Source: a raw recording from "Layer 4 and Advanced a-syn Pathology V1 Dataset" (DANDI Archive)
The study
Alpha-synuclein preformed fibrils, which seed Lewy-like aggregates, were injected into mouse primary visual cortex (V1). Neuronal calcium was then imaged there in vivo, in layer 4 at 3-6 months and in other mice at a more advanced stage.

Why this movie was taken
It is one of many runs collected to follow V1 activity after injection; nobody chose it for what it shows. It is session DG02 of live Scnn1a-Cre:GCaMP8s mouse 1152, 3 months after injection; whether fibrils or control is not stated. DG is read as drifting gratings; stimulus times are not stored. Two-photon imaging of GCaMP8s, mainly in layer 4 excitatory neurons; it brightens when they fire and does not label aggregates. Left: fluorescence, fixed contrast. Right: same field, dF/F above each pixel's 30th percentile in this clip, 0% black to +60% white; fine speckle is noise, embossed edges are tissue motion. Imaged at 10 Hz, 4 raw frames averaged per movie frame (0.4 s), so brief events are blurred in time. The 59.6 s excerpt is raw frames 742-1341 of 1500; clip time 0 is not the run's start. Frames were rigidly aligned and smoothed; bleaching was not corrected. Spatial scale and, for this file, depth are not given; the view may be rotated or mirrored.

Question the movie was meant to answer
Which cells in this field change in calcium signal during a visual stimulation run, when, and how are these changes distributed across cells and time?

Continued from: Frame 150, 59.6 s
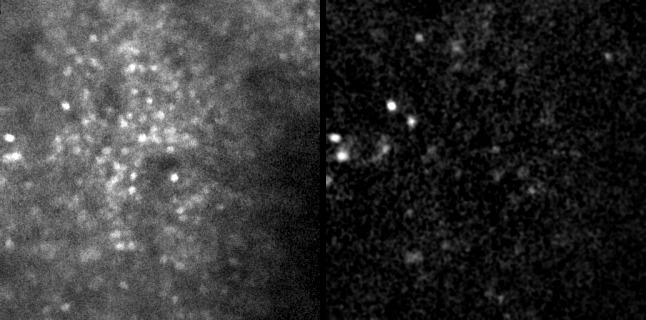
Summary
In V1, mainly layer 4 excitatory neurons amplify thalamic visual input through recurrent connections, and GCaMP8s brightens as their spikes admit calcium. Here small, changing subsets fire while most cells stay near baseline. One lower-cluster neuron is strongly active at 0.0 s; scattered cells follow, with near-coincident recruitment at 3.6 s and 8.8-9.6 s and short episodes near 13.6, 18, 22, 27 and 31-34 s.

Two neighbouring left-edge neurons dominate in turn. The upper fires at about 9-11, 14-18 and 27-30 s, then falls quiet until 58.4 s. The lower jumps up at 36.0 s and stays raised to the end, with a dip to about 20% near 52 s, which implies repeated spiking. About ten scattered cells are raised together at 48.8 s and about fourteen at 56.0 s, up from about three on average. From 52.8 s left-flank neurons join in sequence, and by 59.6 s both left-edge neighbours and two flank cells are active. The tissue moves at 46-49 s and stays slightly sharper afterwards, which may inflate the late counts. Most other field-wide rises come without blurring, so diffuse neuropil calcium or changed light collection explains them at least as well as movement.

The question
The movie answers this partly. It shows clearly which cells change most and when: a lower-cluster neuron (0.0 s), the upper left-edge neuron (8.8, 17.6, 27.2 and 59.6 s), its lower neighbour (36.0-59.6 s), a lower neuron (47 and 51 s) and the left-flank pair (52.8-59.6 s). Activity is sparse and uneven: a few cells last many seconds, most others appear briefly, and the broadest co-activation is near 56 s. Strong late signals concentrate on the left side of the field. Weak events are uncertain, and the dF/F ceiling hides peak sizes. Without stimulus times, no change can be assigned to gratings; without treatment identity, none to alpha-synuclein.

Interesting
1. The lower left-edge neuron stays raised for about 24 s, far outlasting GCaMP8s clearance. Strong drive, an internal state or hyperexcitability could cause this. Elevations of more than 15 s also occur in spontaneous runs of this mouse at 6 months and of another mouse at 3 months, so gratings are not required. In other work, striatal fibril seeding raised spontaneous activity in layer 2/3 of somatosensory cortex (PMC8643497). I am confident of prolonged elevation, less so of its cause. Aligning repeats to stimulus and running records, with a blank-screen control and fibril-control comparison, would test it.

2. Membership changes but cells are reused: the left-edge neighbours fire apart for most of the clip but together at 59.6 s, one upper-cluster neuron returns at 13.6, 18, 22 and 34 s, and the inner flank cell belongs to both the 48.8 s and 59.6 s sets. Overlapping tuning or flexible recurrent ensembles could explain this. Reuse is fairly secure, an ensemble is not. Tuning curves and trial-shuffled correlations across the full run would test it.

3. The bright cell beside the dark gap stays bright in raw fluorescence yet nearly flat in dF/F. It could have high indicator level, raised resting calcium or steady firing hidden by the baseline. Brightness is certain, the cause unknown. Lifetime calcium imaging, or checking for nuclear filling and later phospho-synuclein staining, could separate these.

